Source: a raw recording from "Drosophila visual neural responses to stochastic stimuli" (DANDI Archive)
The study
The authors image motion-detection neurons in the optic lobe of living Drosophila during visual stimulation, and manipulate single cell types to ask how input timing relates to the speed tuning of direction-selective T4 (light-edge) and T5 (dark-edge) cells. Mi4 is an inhibitory input to T4.

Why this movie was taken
It is one of many recordings comparing manipulations; nobody chose it for what it shows, and it may be uneventful. This female fly has Mi4 synaptic output blocked by tetanus toxin. T4 and T5 express GCaMP6f, brighter when calcium rises (two-photon, 930 nm). Left: fluorescence, fixed contrast. Right: dF/F against each pixel's 25th percentile in the clip, black -67% to white +548%, so no change is dark grey. The clip covers the first 780 of 12762 raw frames, four averaged per frame: 195 frames, about 0.31 s apart, 0 to 59.69 s, assuming 13 Hz (the series header says 3 Hz). Smoothed 1 px; scale not recorded; orientation may be rotated or mirrored. Stored frames appear already motion-corrected; 126 raw frames shifted by over 8 px were moved back, leaving black margins and possible jumps. Bleaching is uncorrected. Horizontal stripes or uniform flicker are probably stray stimulus light. Stimulus identity and times in this clip are not stored.

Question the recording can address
Where and when, if at all, does T4/T5 fluorescence change in this fly during the session's first minute?

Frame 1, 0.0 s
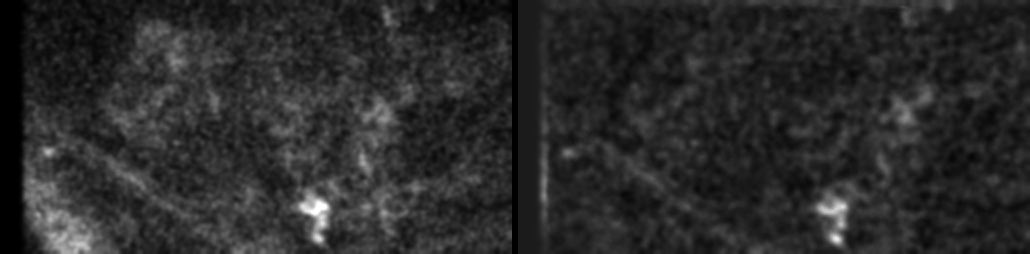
T4 and T5 cells are the fly's first strongly direction-selective neurons for light and dark edges. From other work, T4 dendrites in the medulla combine excitation from Mi1 and Tm3 with inputs such as inhibitory Mi4, offset in space and time; T5 does the equivalent in the lobula. Both send axons to four lobula plate layers, each preferring one direction. Here tetanus toxin cleaves synaptobrevin in Mi4, so Mi4 should no longer release transmitter, which tests how that delayed inhibition shapes T4 speed tuning. T5 does not depend on Mi4 in the same way and offers a comparison. GCaMP6f reports calcium in both cell types.

At the start most of the T4/T5 neuropil sits near its resting calcium, dim in fluorescence and dark grey in dF/F. One compact cluster, probably a few axon terminals or a small group of neurites, is bright in both panels, so its calcium is probably well above its own later baseline. A weaker patch nearby is also modestly raised. The bright corner tissue barely stands out in dF/F, so it holds much indicator rather than being active. The oblique strand resembles a neurite bundle; its faint dF/F trace could be calcium or slight misalignment. One frame cannot show whether a stimulus drives any of this.

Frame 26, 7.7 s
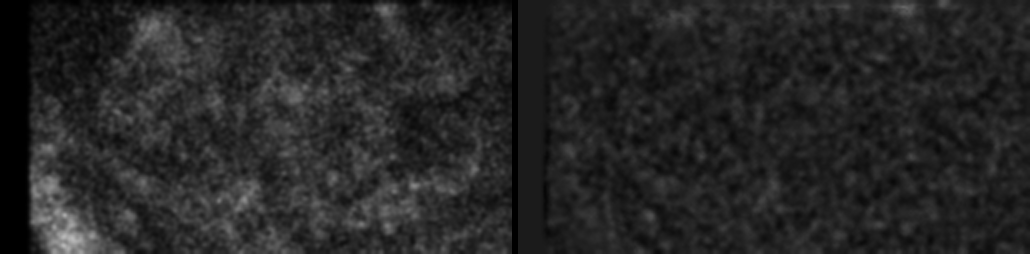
The active cluster of T4/T5 neurites returns to baseline within about 1.5 s. It is still at its height at 0.3 s, has lost about a third of its dF/F by 0.6 s, and is nearly gone by 1.2 s. As the weaker patch beside it fades, a further patch toward the edge of the imaged area rises at 0.3 to 0.6 s and fades by about 1.5 s. Activity therefore steps briefly outward, perhaps the end of a response already under way when recording began. The decline fits GCaMP6f, which in other work decays within several hundred milliseconds once calcium entry stops and pumps and exchangers clear the ion. The surrounding neuropil stays nearly in place, which favours calcium decay over loss of tissue from view.

From then on the T4/T5 population stays quiet, with only flicker-sized variation. Loss of Mi4 release therefore does not by itself produce visible sustained activity here, but T4 and T5 cannot be separated and the stimulus is unknown.

The oblique bundle fades together with the cluster while the tissue hardly moves, so part of its early signal may be calcium in axons. Its faint returns at 5.2 to 6.5 s are weaker and could be slight movement.

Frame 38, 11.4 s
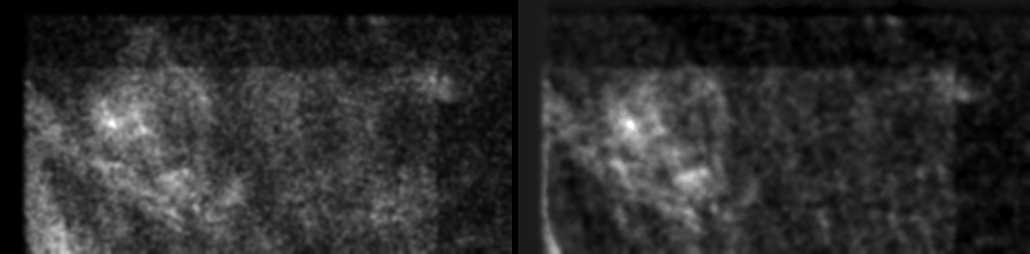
A new burst of T4/T5 activity begins. The population stays quiet to about 9.5 s. The background then brightens evenly until about 10.9 s, even in the darkest, sparsely labelled region, so this part is probably stray light from a brightening display rather than calcium. A small focus on the side away from the oblique bundle brightens from 10.5 s, peaks at 10.8 to 11.1 s and is fading by 11.4 s. Beside the bundle a compact focus appears at 11.1 s, and by 11.4 s it is stronger, with a second focus and a diffuse raised surround. The bundle itself is about twice as bright as at 10.8 s.

GCaMP6f can rise this quickly when depolarization opens calcium channels, and activity confined to a few neurites and their axons would fit a local visual response. The rectangular brightness steps at 11.4 s show that raw frames stored with large shifts were combined here. Recognisable tissue nevertheless lies within about 2% of the field width of its usual place, and the focus beside the bundle precedes the large steps, so displacement is unlikely to explain the burst, although it blurs its shape. Neither a stimulus response nor an Mi4 effect can be proved yet.

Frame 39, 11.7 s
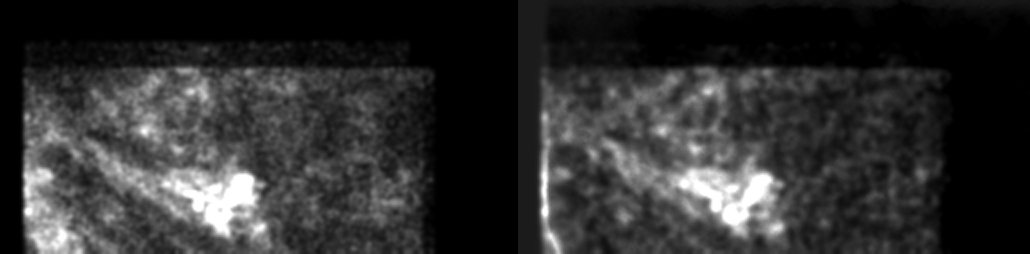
A small group of T4/T5 neurites now carries a very strong signal, probably a local calcium surge. Within one averaged frame, the weaker focus beside the oblique bundle gives way to a lobed, beaded cluster that reaches the display limit in both panels, so its peak cannot be read. The swellings could be axon terminals or dendritic branches filling with calcium as depolarization opens voltage-gated channels. The other strong focus seen at 11.4 s has lost about half its dF/F. The bundle stays bright and the indicator-rich corner tissue begins to brighten too, so several compartments of the active cells may be involved, while neuropil on the far side of the field stays near rest.

The wide blank margins show large shifts in the stored frames, but the remaining tissue still matches its usual place to within about 2% of the field width. Local activity is therefore likelier than displacement, though a change of focus could add to it. In four other flies of this study a strong local response also appears within this second of the session, which favours a shared visual stimulus as the trigger. The preceding background brightening would suit a bright edge, and so T4, but that is a guess. Any contribution of blocked Mi4 release remains unresolved.

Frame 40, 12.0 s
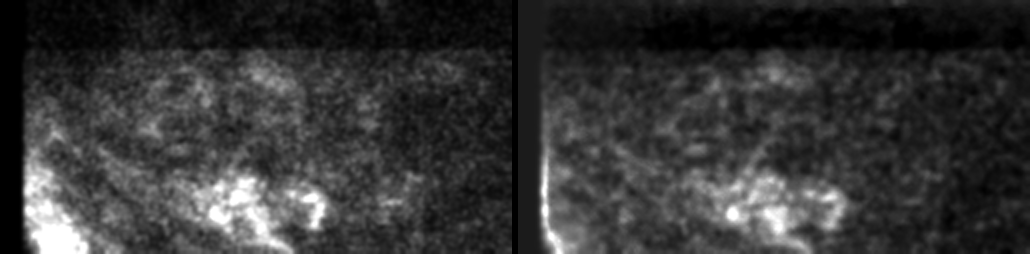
The T4/T5 activity is now weaker at its core but spread over more neurites. The nearly solid, saturated cluster of 11.7 s has broken into moderately bright beads with one intense spot, and a separate hooked neurite beside it, away from the oblique bundle, now stands out. Small foci in the surrounding neuropil have faded. Calcium clearance from the first neurites while neighbours are still active would fit GCaMP6f kinetics, and a visual edge crossing adjacent receptive fields could produce such a sequence, though that is a guess.

The indicator-rich corner tissue has doubled in fluorescence since 11.4 s and shows a clear dF/F rise, while the matched tissue stays within about 2% of the field width of its usual place. It too is probably taking up calcium, perhaps because it holds cell bodies or other branches of the responding cells; its identity is not certain. The bundle is fading from its brightness at 11.4 to 11.7 s, as expected if its axons carried part of the response. Because the cluster stays well above baseline with the tissue nearly in place, a real calcium rise is much more likely than displacement. Its change of shape may still partly reflect a different focal plane.

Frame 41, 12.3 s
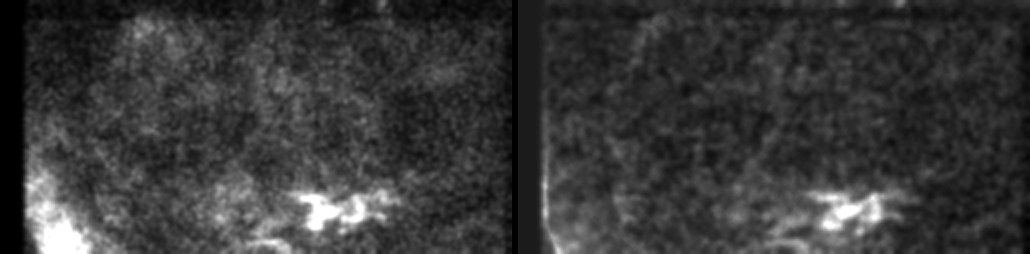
The T4/T5 activity now occupies a different, neighbouring set of neurites, farther from the oblique bundle. The beaded cluster that dominated at 12.0 s has dropped to a faint haze, while a compact branched group, overlapping the place of the hooked neurite and extending beyond it, is intensely bright in both panels. Since 11.7 s the signal has stepped in one direction away from the bundle, which strengthens the idea of sequential activation. T4 and T5 are known to map visual space column by column, so an edge crossing the eye could activate neighbouring cells in turn, each clearing calcium as the next fills. That remains a guess without stimulus times.

The field margin has shifted again, so some change of focal plane is likely. However, the indicator-rich corner tissue stays nearly in place, so simple sideways displacement does not easily explain the handover. An effect of blocked Mi4 release cannot be judged from this one event.

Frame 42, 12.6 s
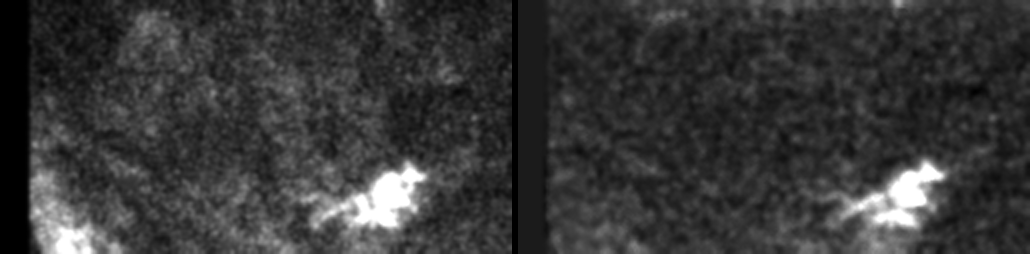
The T4/T5 activity has stepped on again in the same direction, away from the oblique bundle, and is now stronger. The branched group that led at 12.3 s has dimmed to a thin, tapering neurite, while the neurites just beyond it, where there were only fine, moderately bright branches, have filled into a thick lobed cluster that saturates both panels. This third consecutive step fits columns of T4 or T5 cells being recruited in turn, each set clearing calcium as the next depolarizes, as known retinotopy would predict for an edge crossing the eye. The link to an edge is still a guess.

The cluster moved much farther than the frame margin and the indicator-rich corner tissue, so sideways brain movement alone does not explain it, though a tilt in focus could still expose different branches. The rest of the neuropil stays near baseline, so the activity remains local. Saturation hides the peak, and no effect of silencing Mi4 can be read from it.

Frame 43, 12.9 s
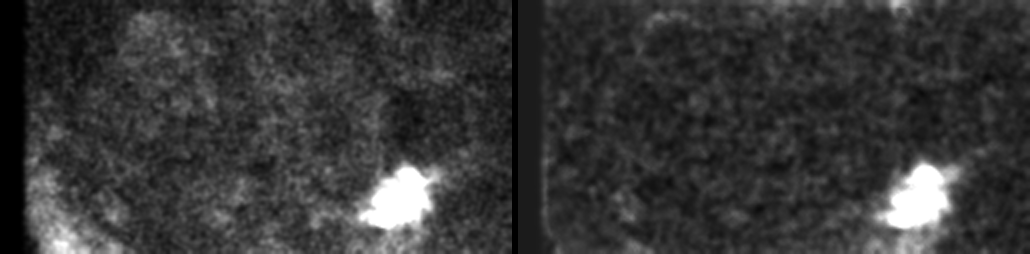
The T4/T5 activity has consolidated more than it has moved. The thin neurite trailing toward the oblique bundle has lost its signal, while the gap between the two bright lobes and the notch on the leading side have filled, leaving one compact, saturated mass with a faint fringe just beyond it. Calcium is probably clearing from the neurites recruited earlier as more of their neighbours fill. The centre advances only slightly, less than in the previous steps, so the sequence is slowing or now overlaps tissue that is still active. An edge lingering in or crossing those receptive fields could do this, but so could slow GCaMP6f decay added to new activity.

The faint outlines now seen elsewhere in dF/F look like small tissue displacement, and a change of focus could also have merged the lobes. Most other neuropil stays at baseline, so the activity remains local. Saturation hides whether calcium is still rising.

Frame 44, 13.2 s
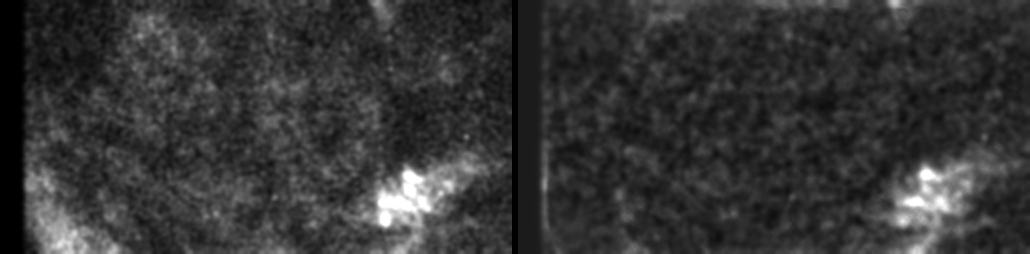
The T4/T5 activity is now subsiding in the neurites that had peaked, while weaker activity reaches the neighbours beyond them. The saturated mass of 12.9 s has broken within one averaged frame into a few bright beads set in a dimmer mesh. The strongest beads lie inside the former mass, and its upper lobe stays almost in place, so calcium is probably clearing from the same neurites, at a rate that fits GCaMP6f once channels close. The remaining beads may be terminals or branch points that filled most or emptied more slowly.

On the leading side, the faint fringe has widened into a diffuse, moderately bright patch in both panels. This looks like a further step in the sequence, with weaker or just-starting recruitment, so the pause at 12.9 s was probably overlap rather than a stop. The field margin and corner tissue barely move, which argues against sideways displacement, but a focus change could still contribute.

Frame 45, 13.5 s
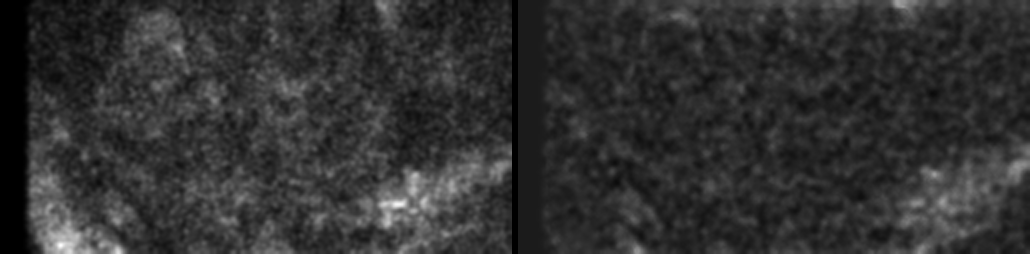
Calcium is now falling fast in the T4/T5 neurites that had peaked, while the weaker leading activity reaches the edge of the imaged area. The brightest beads of 13.2 s lose much of their dF/F within one averaged frame, yet the upper bead and the two below it remain recognisable almost in place. Dimming of the same structures, rather than their replacement by others, favours calcium clearance over displacement, and the speed fits GCaMP6f, although a slight focus shift could add to the loss.

Beyond them the signal forms a diffuse band, and a new moderately bright patch appears at its far end, where tissue was near baseline at 13.2 s. This continues the earlier direction of travel, but the recruitment is weaker and less compact, perhaps because fewer cells respond or their processes lie partly out of focus. If the sequence continues, it will leave view, so a later fade here would not prove that it stopped. The faint outlines near the oblique bundle are probably movement.

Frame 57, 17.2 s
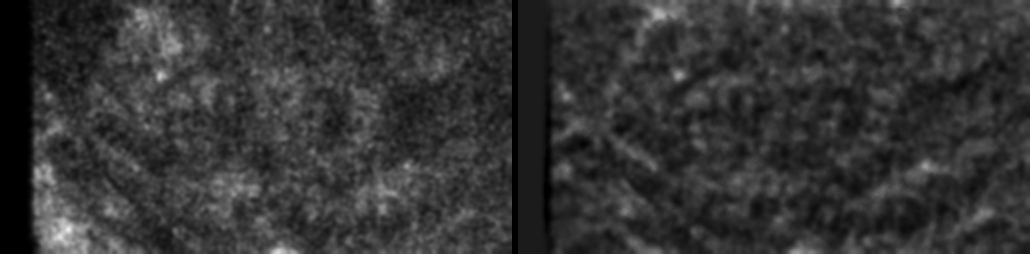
The T4/T5 neurites that carried the travelling signal return close to resting calcium, and no new step follows in view. The neurites that peaked lose roughly three quarters of their remaining dF/F in each averaged frame after 13.2 s and are near baseline by 14.2 s. This is probably GCaMP6f reporting pumps and exchangers clearing calcium after its entry stops. The patch at the edge of the imaged area fades more slowly and is still weakly raised at about 15 s, so activity there or beyond may have lasted longer. A small bar and neighbouring beads remain dimly recognisable in nearly the same place through 16.6 s, strengthening clearance over loss of focus.

The whole field stays somewhat brighter than before the response, including the darkest region. Such a uniform step is probably stray light from a display that remains bright, not lasting calcium.

By 17.2 s the oblique bundle and other borders reappear in dF/F as paired light and dark lines, which indicates brain movement rather than calcium. Without Mi4 output the response still ends promptly, but its decay cannot be called normal without a control.

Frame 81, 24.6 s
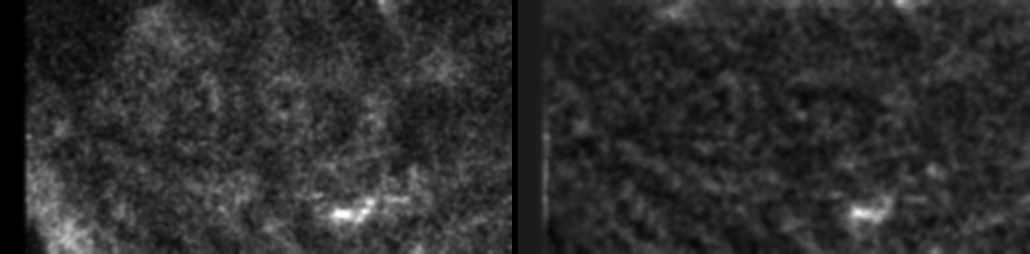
A second travelling T4/T5 response is under way, and it runs outward from the oblique bundle as the first did. The population is mostly quiet until about 23.5 s. From 18.5 to 23.7 s the brain is displaced by up to about a tenth of the field height. The beaded strip at 18.5 s and the small foci at the edge of the imaged area at 22.2 to 23.7 s fall within this displacement, and the foci fade as it relaxes, so both are more likely tissue shifted into view than responses.

At 23.7 s a group of neurites lights up beside the bundle. At 24.0 s it is weaker and a second group appears beyond it, which leads at 24.3 s. By 24.6 s a compact, branched cluster farther from the bundle is bright in both panels. The front advances at about 0.3 field widths per second, much as in the first response, and far farther than the tissue moves, so calcium is probably filling successive neighbouring cells. A visual edge crossing retinotopic columns would do this. Recurrence of the same path at nearly the same speed favours a repeated stimulus over spontaneous activity. Mi4's role stays unresolved.

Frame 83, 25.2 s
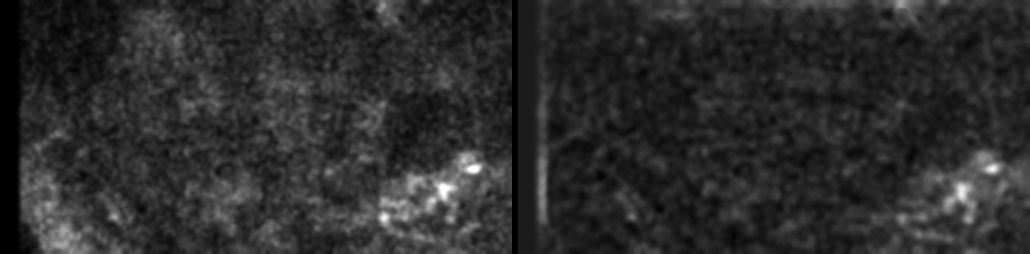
The second T4/T5 response moves on to other neurites, farther from the oblique bundle. The compact cluster of 24.6 s drops most of the way to baseline by 24.9 s, leaving little raised signal, and at 25.2 s a larger, beaded group fills abruptly beyond the small bar, toward the nearby edge of the imaged area. Its strongest spots and branched core are bright in both panels, amid a diffuse haze of weaker activity. Calcium is probably entering many terminals or branches there as their cells depolarize.

This step continues the outward path from beside the bundle. Four other flies of this study, with Mi4 or other cell types manipulated, also show a travelling response in these same seconds of the session. A shared visual stimulus crossing neighbouring retinotopic columns is therefore the likeliest cause, and blocked Mi4 release is not needed to produce it.

A bead at the group's inner end stays in place from 24.9 to 25.2 s, and the tissue shifts only slightly, so sideways displacement does not explain the advance. The first cluster lost about four fifths of its excess dF/F within one averaged frame, similar to the fast phase of decay after the first response, so calcium clearance alone could account for it.

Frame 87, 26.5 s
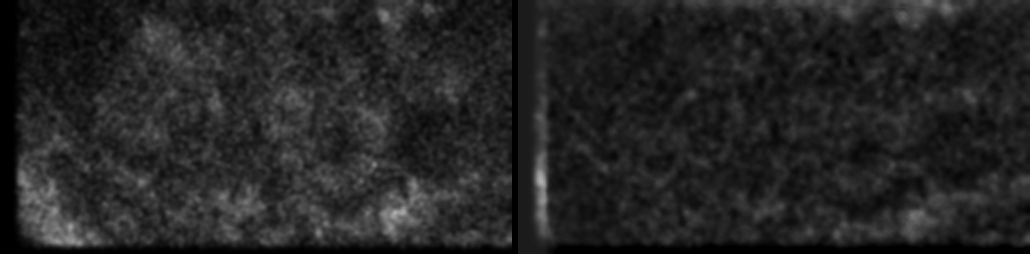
The second T4/T5 event ends quickly, and the neurites return to near-resting calcium by 26.2 s. At 25.5 s the branched core and the bright terminal-like spot still sit in nearly the same places, but the core's lower branches have dimmed, so calcium is probably already clearing there. Weak haze persists toward the edge of the imaged area, but no compact new group fills, so a further outward step is not shown.

The steepest loss comes between 25.5 and 25.8 s, when both strong foci lose roughly three quarters of their excess dF/F. The tissue barely shifts meanwhile, and the first event's neurites cleared by a similar fraction per averaged frame, so calcium clearance explains the drop without a focus change. The evenly raised background has also fallen by 26 s, even in the darkest region, as it would if the display darkened. A dark edge, which would drive T5, is therefore a reasonable guess for this event.

At 26.5 s a weak patch reappears near the group's inner end as the field margin shifts. This is more likely movement than a new response.

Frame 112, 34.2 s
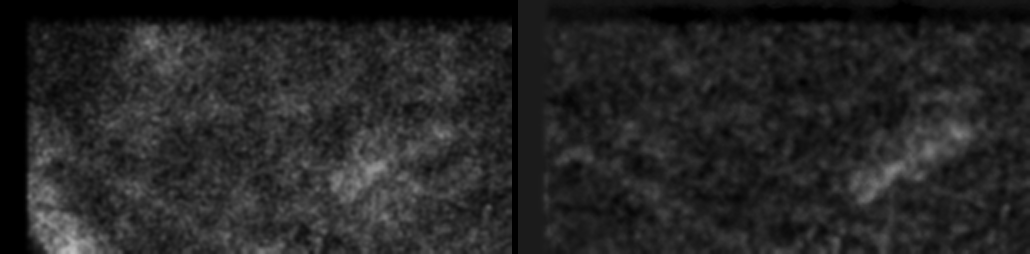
A third travelling T4/T5 response begins, and this one runs inward, from the edge of the imaged area toward the oblique bundle. The population stays near resting calcium until about 33.2 s. The patch from 26.5 s fades as the field margin returns, which supports movement as its cause. The small bar and indicator-rich corner tissue remain in view with little dF/F, so the silence is not simply loss of the neurites. Without Mi4 release, these cells still rest quietly between events.

At 33.5 s a curved band of neurites brightens at the edge of the field while the tissue is in its usual place. At 33.8 s a pair of foci is raised slightly farther in, and by 34.2 s a beaded, oblique strip extends farther toward the bundle, moderately bright in both panels but below the saturation of the first event. Calcium is probably rising in successive rows of terminals or branches. The direction is opposite to the two earlier responses, as expected if an edge now crosses the eye the other way.

Blank margins open at 33.8 s and the image matches the resting tissue less well, so shapes then may be distorted, but the band precedes them and displacement alone cannot explain the sequence.

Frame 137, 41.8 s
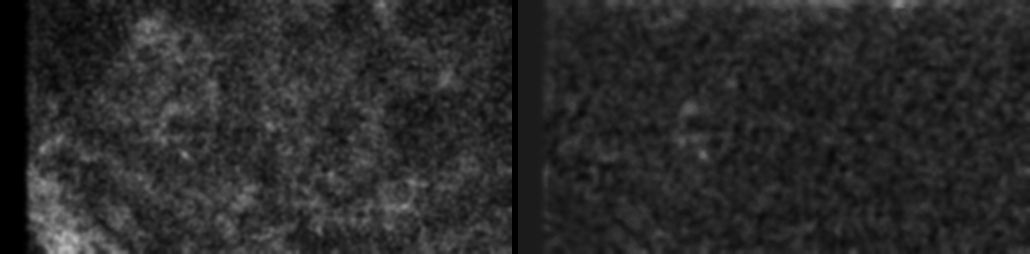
The inward T4/T5 response continues to the oblique bundle and ends. At 34.5 s a bright focus with a short process leads, closer to the bundle than the strip of 34.2 s. It fades by 34.8 s, and after a gap of about half a second a group beside the bundle brightens at 35.4 s, then clears by about 36 s. The bundle brightens at 35.1 to 35.4 s while the tissue is in its usual place, so its axons are probably carrying calcium too. The front crosses the field at about 0.3 field widths per second, as in the two earlier responses but in the opposite direction. The corner tissue also brightens briefly at 34.8 s, and the background rises evenly again, as a brightening display would cause, which makes a bright edge a reasonable guess.

Afterwards the population stays quiet. Curved outlines at 39.4 s reflect displacement, and the small foci seen at times beside the bundle up to 41.8 s are too weak to separate from a focus change.

Four other flies of this study respond in these same seconds, and in each the direction is likewise reversed from the earlier two responses. A shared moving stimulus is therefore much likelier than spontaneous activity or fly movement, while Mi4's contribution remains untested.

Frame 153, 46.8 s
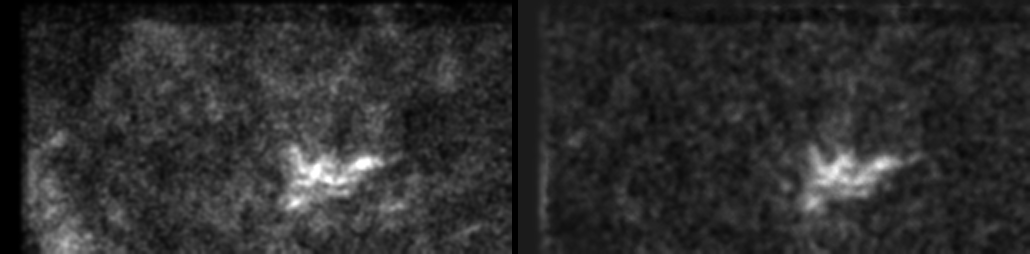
A fourth travelling T4/T5 response starts after about ten quiet seconds and again runs inward, toward the oblique bundle. The weak foci of 41.8 s fade by 43.4 s without growing, so they were not its start. At 45.8 s a faint ring of neurites appears near the edge of the imaged area, at 46.2 s oblique strips are raised slightly farther in, and at 46.5 s a compact beaded group lights up closer to the bundle. By 46.8 s the next group is much brighter: several branches meet in a bright core, with one long tapering process and a separate spot beside it, bright in both panels. Calcium has probably entered connected terminals or branches of neighbouring cells in turn, while surrounding neuropil stays near rest.

The tissue is displaced sideways at 46.2 s, so the faint strips of that moment are uncertain, but by 46.5 s it is back in place and the later steps cannot be displacement. A dim band at the field margin and slight dimming of the corner tissue leave room for a small focus change.

The response comes about 12 s after the previous one and takes the same direction, favouring a repeating visual trigger. Mi4's role remains untested.

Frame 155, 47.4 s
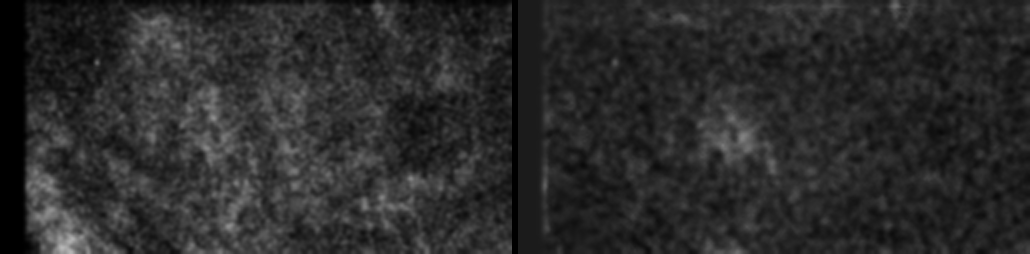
The fourth T4/T5 response keeps moving toward the oblique bundle as it weakens. By 47.1 s the long tapering process and most of the branched core have dimmed. Bright spots remain at the core's inner end, and a small separate process has lit up beyond them. By 47.4 s these too are near baseline, and a diffuse, modest patch has risen farther along, much clearer in dF/F than in fluorescence.

The successive positions suggest neighbouring cells filling in turn as earlier ones clear calcium, with quickly weakening recruitment. The front travels at about 0.3 field widths per second, like the earlier responses, and opposite in direction to the first two. An edge crossing retinotopic columns would do this, and four other flies of this study respond in the same seconds, so a shared moving stimulus is the likeliest cause.

The core's loss between 47.1 and 47.4 s, about four fifths of its excess dF/F, matches the clearance seen after the earlier responses. The field margin returns in that interval, but the tissue barely shifts and the corner tissue keeps its brightness, so a focus change is not needed to explain the fade. The uniform background also begins to fall, which would suit a dark edge. Mi4's role remains untested.

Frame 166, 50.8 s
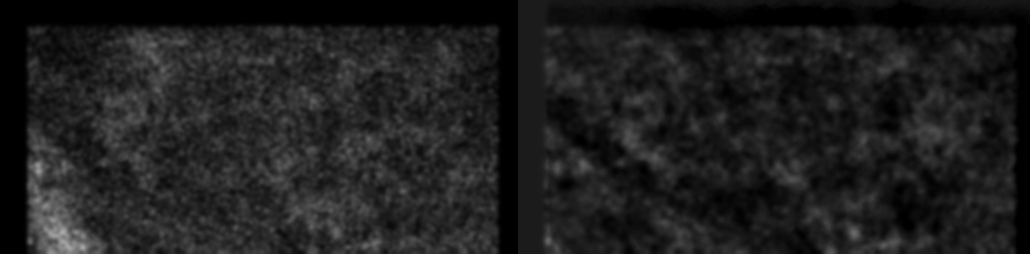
The fourth T4/T5 response takes one last inward step and ends. At 47.7 s the diffuse patch is weaker and has shifted a little farther toward the oblique bundle, and it is gone by 48.0 s. The population then rests near baseline through 50.2 s. No further group fills, while the corner tissue and dim neuropil stay in view, so calcium has probably cleared and the sequence has ended here. The patch's loss within about 0.6 s fits GCaMP6f for a modest rise.

At 50.8 s the brain is strongly displaced: blank margins open on two sides, and dF/F becomes a mottle of light and dark patches, with a dark oblique band beside the corner tissue. Paired gains and losses mean labelled tissue has moved against its pixel baselines, not that calcium rose broadly. The image now resembles the resting tissue poorly at any sideways shift, so the focal plane has probably changed as well. This large disturbance produces no saturated cluster, which weakens displacement alone as the cause of the earlier strong events. It also shows that movement need not coincide immediately with strong activity. Mi4's role remains untested.

